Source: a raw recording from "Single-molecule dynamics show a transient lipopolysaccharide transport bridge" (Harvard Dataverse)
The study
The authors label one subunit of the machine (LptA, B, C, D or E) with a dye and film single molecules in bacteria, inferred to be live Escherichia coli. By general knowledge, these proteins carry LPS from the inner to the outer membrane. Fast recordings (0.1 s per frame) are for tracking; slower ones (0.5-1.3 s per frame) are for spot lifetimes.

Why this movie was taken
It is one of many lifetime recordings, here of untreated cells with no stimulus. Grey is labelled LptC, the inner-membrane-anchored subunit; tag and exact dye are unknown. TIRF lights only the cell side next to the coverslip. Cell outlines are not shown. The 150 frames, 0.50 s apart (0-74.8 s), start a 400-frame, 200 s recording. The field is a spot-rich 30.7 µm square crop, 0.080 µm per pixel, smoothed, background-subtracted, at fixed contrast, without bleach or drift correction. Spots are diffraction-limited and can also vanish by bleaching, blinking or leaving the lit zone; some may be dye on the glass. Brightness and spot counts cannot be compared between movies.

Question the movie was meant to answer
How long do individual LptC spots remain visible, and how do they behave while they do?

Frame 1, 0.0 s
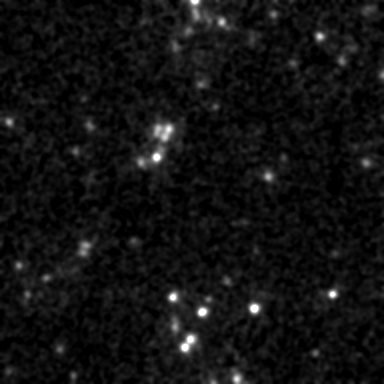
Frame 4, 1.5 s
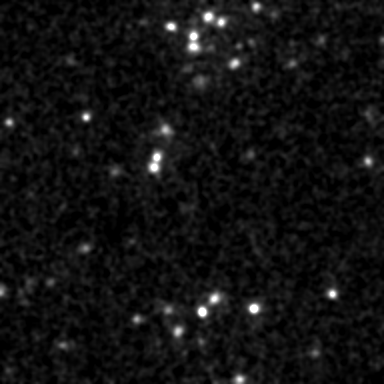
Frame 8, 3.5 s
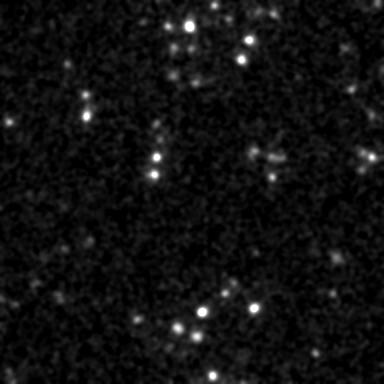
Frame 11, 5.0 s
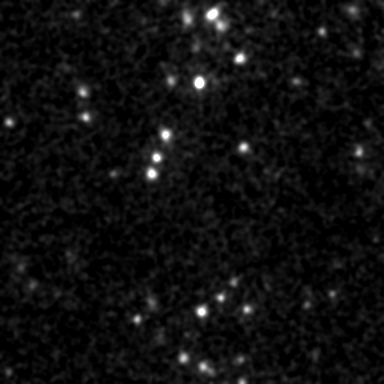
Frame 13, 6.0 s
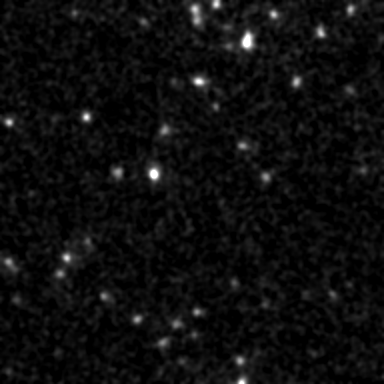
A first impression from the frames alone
One spot-sized area is reoccupied by LptC from the first seconds to the last frame. Seen: a spot lies within roughly 0.5 µm of one place at 2.0, 4.0-6.0, 8.5-11.5, 19.1-23.1, 30.6, 46.7-55.2, 61.7, 68.3 and 74.8 s, with fainter signal at 0, 1.5, 27.6 and 57.2 s, and clear gaps between (for example 12.6-14.6 and 34-36 s). The notes treated these as separate captures or blinks. Inference: this may be a preferred stopping place, such as a patch of outer-membrane partners that different LptC copies visit, or a cell end where projection stacks molecules. One blinking dye fits poorly, because brightness, shape and exact position differ between visits.

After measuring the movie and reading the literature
Repeated LptC visits need no special docking site
Labelled LptC spots reappeared in one area of one bacterium in 67 of 150 frames, but its fullest area was no busier than when the same movements were placed at random along that short cell, so no special stopping place is needed to explain it.

LptC, anchored in the inner membrane, helps pass LPS to the outer membrane. A place that LptC kept revisiting could mark a docking patch. Deciding this properly needs a second-colour LptD or LptE image and cell outlines, neither available. What can be tested is whether the place is busier than chance, and stays so.

The recurrence is partly real. Eighteen of the 21 listed visits have a localisation within 0.5 µm of (201,83), and a spot lies within 0.48 µm in 67 of 150 frames. But the site is not reoccupied throughout: it is empty for 30 frames, about 58.7-73.8 s, then filled in the last three, while the rest of the strip stays busy. Drift is negligible, and the wandering position argues against one stuck dye.

The area is not spot-sized. It is 0.96 µm across, on a strip about 2.5 µm long, presumably one cell. Windows all along the strip fill repeatedly, with 9-19 visits each; the fullest holds 70 frames.

Is 70 too many? With every localisation independent, mildly (expected 60.7, p=0.01). One molecule, however, fills consecutive frames. Keeping tracks intact and placing them at random gives 66-77, with none of four linking rules significant (p 0.23-0.83). Simulated diffusion on a TIRF-lit rod gives 63-75. A fixed site should also make the first half of the movie predict the second; the correlation is negative (r=-0.53).

Some measurements lean the other way: the axial distribution is slightly non-uniform, steps are slightly shorter in the lower half, and the fullest window is nearly the same in both halves. Power is limited as well: a planted site taking half the tracks is found in 78-100% of runs, one taking 15% in 13-28%. A strong hotspot is unlikely; a weak one is not excluded.

Elsewhere, 7 of 7 other strips in this movie show windows visited 9-19 times, as do strips in 2 of 3 other movies measured. Three of 9 other strips look more concentrated than chance under one linking rule, none under another; the reported strip under neither.

The source paper could not be opened. The nearest opened paper reports discrete LptD and new-LPS patches; another infers that docking points are not limiting. Neither shows LptC revisits.

Conclusion, for this one strip: ordinary passage of mobile LptC through a large part of a short, crowded cell (about 85%, inferred). Still-frame selection and TIRF projection can make such a place look special. The cause of each return is untested.

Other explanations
1. Weak preferred site, such as an outer-membrane partner patch (about 8%). For: the three 'against' points above. Against: track-preserving nulls and negative split-half correlation. Power is limited: the window test finds a planted site taking 50% of tracks in 78-100% of runs, 30% in 33-88%, 15% in 13-28%; the split-half test finds them in 78%, 25% and 12%. The needed second-colour LptD/LptE test cannot be run here.
2. Cell-end projection or stacking as main cause (about 5%). For: lower part of the strip. Against: best window centred about 0.7 µm from the lowest localisations. No outline, so not measurable.
3. One blinking stuck dye (under 2%). Against: position wanders several px, fixed spots do not.
4. Drift or processing (under 1%): fixed spots stable.
Excerpting matters: still frames hid the long late gap and occupancy elsewhere on the strip, and choosing the fullest place after looking makes any strip seem to have a favourite. TIRF projection also folds membrane onto a small area.

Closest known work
- PMC13590524 (opened, passages read), nearest. Same: discrete places of LPS delivery in E. coli; LptD puncta coincide with new-LPS patches. Differs: two-colour dSTORM, no LptC, no live revisits.
- PMC11898776 (opened, passages read). Same: where LPS transport occurs in live E. coli. Differs: bulk WGA label; insertion along the cylinder and division site, not old poles; authors infer LptD docking points are not limiting.
- PMC5147803 (opened, passages read). Same: single-molecule motion of E. coli membrane proteins modelled on a curved rod. Differs: TonB and FepA, confined domains, no revisits.
- PMC10842706 (source, could not be opened).
Left as new: nothing established; LptC revisits to a fixed place were not found in print but are also not shown here.

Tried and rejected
- Independent-localisation nulls: p=0.053 on a slightly short strip, p=0.01 on the matched strip. Not relied on: consecutive frames share molecules.
- Automatic cell screen over six movies: large z scores come partly from stuck spots and tiny regions.
- Occupied-fraction statistic from the simulation (P 0.97-1.0): simulated localisations overlap in time more than real ones.
- First track-block null (p=0.92): strip slightly short; repeated in checks.
- Phase-contrast movie (other7): no usable cell-end test.
- My earlier wording that the 30-frame gap separates early and late groups was wrong: it precedes only the last 3 occupied frames.

